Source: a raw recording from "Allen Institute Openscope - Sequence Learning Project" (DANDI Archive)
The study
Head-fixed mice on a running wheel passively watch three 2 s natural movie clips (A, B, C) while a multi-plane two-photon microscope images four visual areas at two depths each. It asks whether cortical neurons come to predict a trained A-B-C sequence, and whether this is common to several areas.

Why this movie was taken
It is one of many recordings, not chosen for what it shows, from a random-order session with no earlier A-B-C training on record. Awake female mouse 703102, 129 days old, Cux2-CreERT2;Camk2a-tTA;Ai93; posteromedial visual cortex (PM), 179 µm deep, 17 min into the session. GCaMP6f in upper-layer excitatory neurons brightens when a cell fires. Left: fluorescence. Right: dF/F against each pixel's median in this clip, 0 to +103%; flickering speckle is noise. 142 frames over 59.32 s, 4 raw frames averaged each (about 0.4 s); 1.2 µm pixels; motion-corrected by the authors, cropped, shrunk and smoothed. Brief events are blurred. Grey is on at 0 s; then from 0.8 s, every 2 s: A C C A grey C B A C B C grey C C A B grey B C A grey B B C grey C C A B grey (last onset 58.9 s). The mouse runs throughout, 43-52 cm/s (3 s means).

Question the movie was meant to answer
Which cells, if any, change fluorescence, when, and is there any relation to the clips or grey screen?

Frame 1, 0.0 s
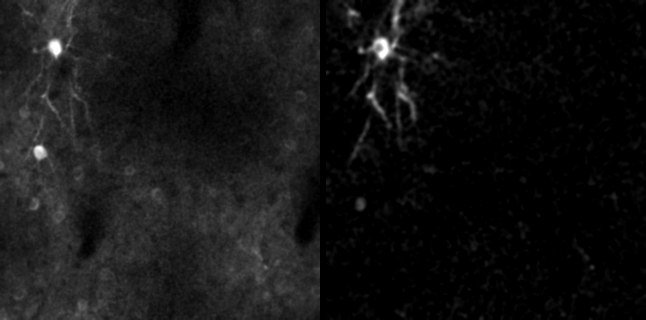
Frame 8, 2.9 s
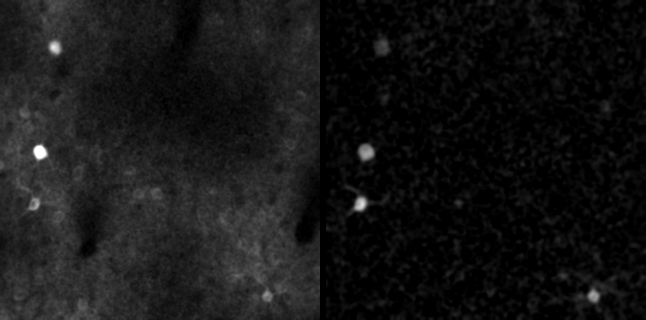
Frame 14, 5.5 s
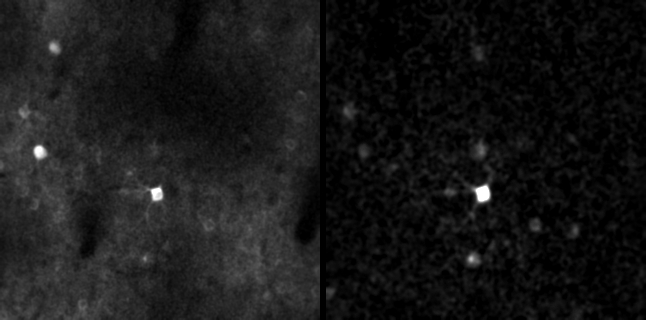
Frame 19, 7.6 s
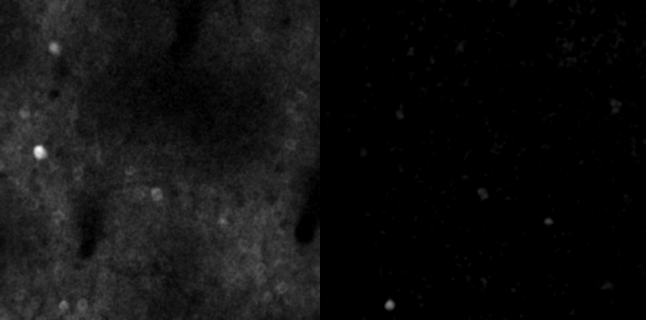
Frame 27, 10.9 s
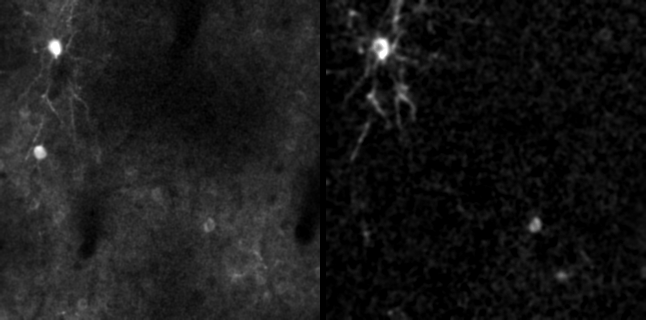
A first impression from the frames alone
Grey-burst latency seems set by which clip came before: late after A, early after B or C. The notes call the grey onset variable (0.3 to 1.6 s). Sorted by the preceding clip, it separates. After A (grey at 8.8 and 40.8 s) the cell is silent or barely loading 1.3 s in, and fills only by 10.5 and 42.5 s. After C (22.8, 48.8 s) and B (32.8 s) it is loading or full by 0.3 to 0.8 s (23.6, 33.2, 49.2 s). A pure grey or anticipation signal should not depend on the previous clip; a clip-offset response, rebound from clip-specific inhibition, or a trace of the past clip could. In the opening frame the cell is already full about 1.2 s into grey, as at 24.0 s and unlike 10.1 s, so the rule retrodicts that the clip before this movie was B or C. The split is two against three trials and was found after the fact. The last grey, after B, is still quiet at 0.4 s, which is mildly against it.

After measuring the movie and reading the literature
Grey-screen neuron fires late after one clip
One visual-cortex cell that fires when the screen goes grey fired about one second later on the two occasions when clip A came first than on the three occasions when clip B or C came first, but five trials in one minute cannot show that the earlier clip sets the timing.

The test that would settle this, the cell's latency over the whole session sorted by preceding clip, cannot be run here. What follows rests on one cell and five full greys.

One bright upper-layer PM neuron fills its soma and dendrites when the screen goes grey. I measured the dendrites, because the soma is clipped at its peaks. It bursts in five of five full greys. Half-rise comes 1.47 and 1.45 s after grey onset when clip A came before (2 of 2), and 0.67, 0.45 and 0.43 s when C, C and B came before (3 of 3). Twelve combinations of dendrite region and threshold, with the mask rebuilt without the measured trial, keep the split. Peak sizes are alike, so the difference is in timing, and it exceeds the 0.42 s averaging step. Cells locked to the clips keep time. The observation is confirmed.

The cell has one small event outside grey, at 21.4 s. In a training movie of the same field five days later, without grey, the matched cell is silent for 59 s; it may have been grey-specific, or may no longer have responded.

Does the previous clip set the delay? I cannot tell. Number of clips, elapsed time, running speed and starting fluorescence do not order the five trials, which disfavours plain counting. But the exact permutation P is 0.13, and one of the two-trial clips separates perfectly in a third of random labelings. Both late trials followed C then A, so the last clip cannot be told from the last two. The two greys after B differ: one is loading at 0.34 s, the other silent at 0.42 s when the film ends. The opening grey looks early, but what preceded it is unknown.

Other cells speak against a shared rule. In LM of the same mouse and session, one grey-active cell's latency ranges from 0.95 to 2.13 s, overlapping after B and C, and it fails after the single A; jitter of this size occurs anyway. A second is prompt after A, prompt after two of three C, and late or absent after B, which hints at context but contradicts 'late after A'. Three movies of other mice gave no reliable grey cell with a detector that can miss cells.

No source paper was found and the record does not mention this. The nearest paper opened, PMC10849505, reports early and late grey-active cells in mouse V1; PMC2785877 shows that responses to a blank carry information on the preceding image in cat. In the passages read, neither sorts one cell's grey latency by the preceding clip; that is what would be new. I judge chance and context about equally likely, and last-clip dependence itself about 0.3.

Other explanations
1. Chance grouping of a jittery grey response (about 0.5). For: n=5, grouping found afterwards, P 0.13-0.33; an LM grey cell in the same session ranges from 0.95 to 2.13 s, overlapping for B and C, and fails in some greys. Against: the two A latencies agree to 0.02 s.
2. Two-clip context (C-A late; B-C and A-B early): fits as perfectly as last-clip identity and cannot be separated from it (about 0.15).
3. Rebound or release from clip-specific inhibition, or adaptation to A's last frames: a mechanism for the context reading, untested.
4. Delayed offset response to A against a prompt grey response: same data, not separable.
5. Anticipation from elapsed time or number of clips: disfavoured.
6. Arousal, eye movement or pupil: coarse running speed does not explain it; eyes untested.
7. Artefact. Projection: single plane, none. Averaging of 4 raw frames (0.42 s) and smoothing blur each latency but cannot make a 0.78 s gap that follows trials. Saturation avoided by dendrites; clock and motion unlikely. Excerpting is the real risk: 59 s holds only five full greys and could show a chance grouping.

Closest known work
Nearest: PMC10849505 (opened, passages), mouse V1 L2/3 two-photon, grating sequences. It classifies grey-responsive cells, finds a subpopulation active about 300 ms after grey onset and another ramping late in the grey, present at baseline; a decoder could often tell which sequence a grey period belonged to (the authors went on to consider slow change over the session). Same: upper-layer cells active early or late in grey. Differs: V1 and gratings; in the passages read, one cell's latency is not sorted by the last stimulus.
PMC2785877 (opened, passages): anaesthetised cat area 17; responses to a later stimulus, even a blank white screen, carry information on the preceding one, with strong off-responses. Same principle; differs in species, time scale (hundreds of ms) and population decoding.
PMC9525174 (opened, passages): offset responses in awake mouse auditory cortex depend on recent sound history; another modality, repeated noise bursts.
PMC5532795 (abstract only): review of adaptation to natural stimuli.
Left as new, if real: a shift of 0.8-1 s in one PM cell's grey burst with the preceding natural clip.

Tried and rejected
Soma peak time as latency: rejected, clipped. Running, time since last grey, number of clips and pre-grey baseline: no ordering. Clock error: clip-locked cells argue against it. ROI or threshold choice: 12 of 12 versions keep the split.
Second bright PM cell (x40, y151) as support: it bursts late in the opening grey and once each after C and B, not after A (0 of 2), but also fails after C at 48.9 s; suggestive only.
LM cell (x47, y10): dendritic bursts after C 0.46, 1.17, 0.53 s; after A 0.44 s; after B absent, absent, 1.37 s. This separates B from the rest, but a perfect split of either three-trial clip happens in 10% of labelings, it was found afterwards, and its A trial contradicts 'late after A' as a general rule. Its soma shows slower, weaker rises in the B greys where no dendritic burst was seen.
LM cell (x149, y116): after B 2.13, 1.81, 0.95 s; after C absent, 1.17, 1.79 s; after A absent: no sorting.
The silence in the training movie is weaker evidence than it looks: another day, cell matched by position and appearance only, and a bright cell may have stopped responding.

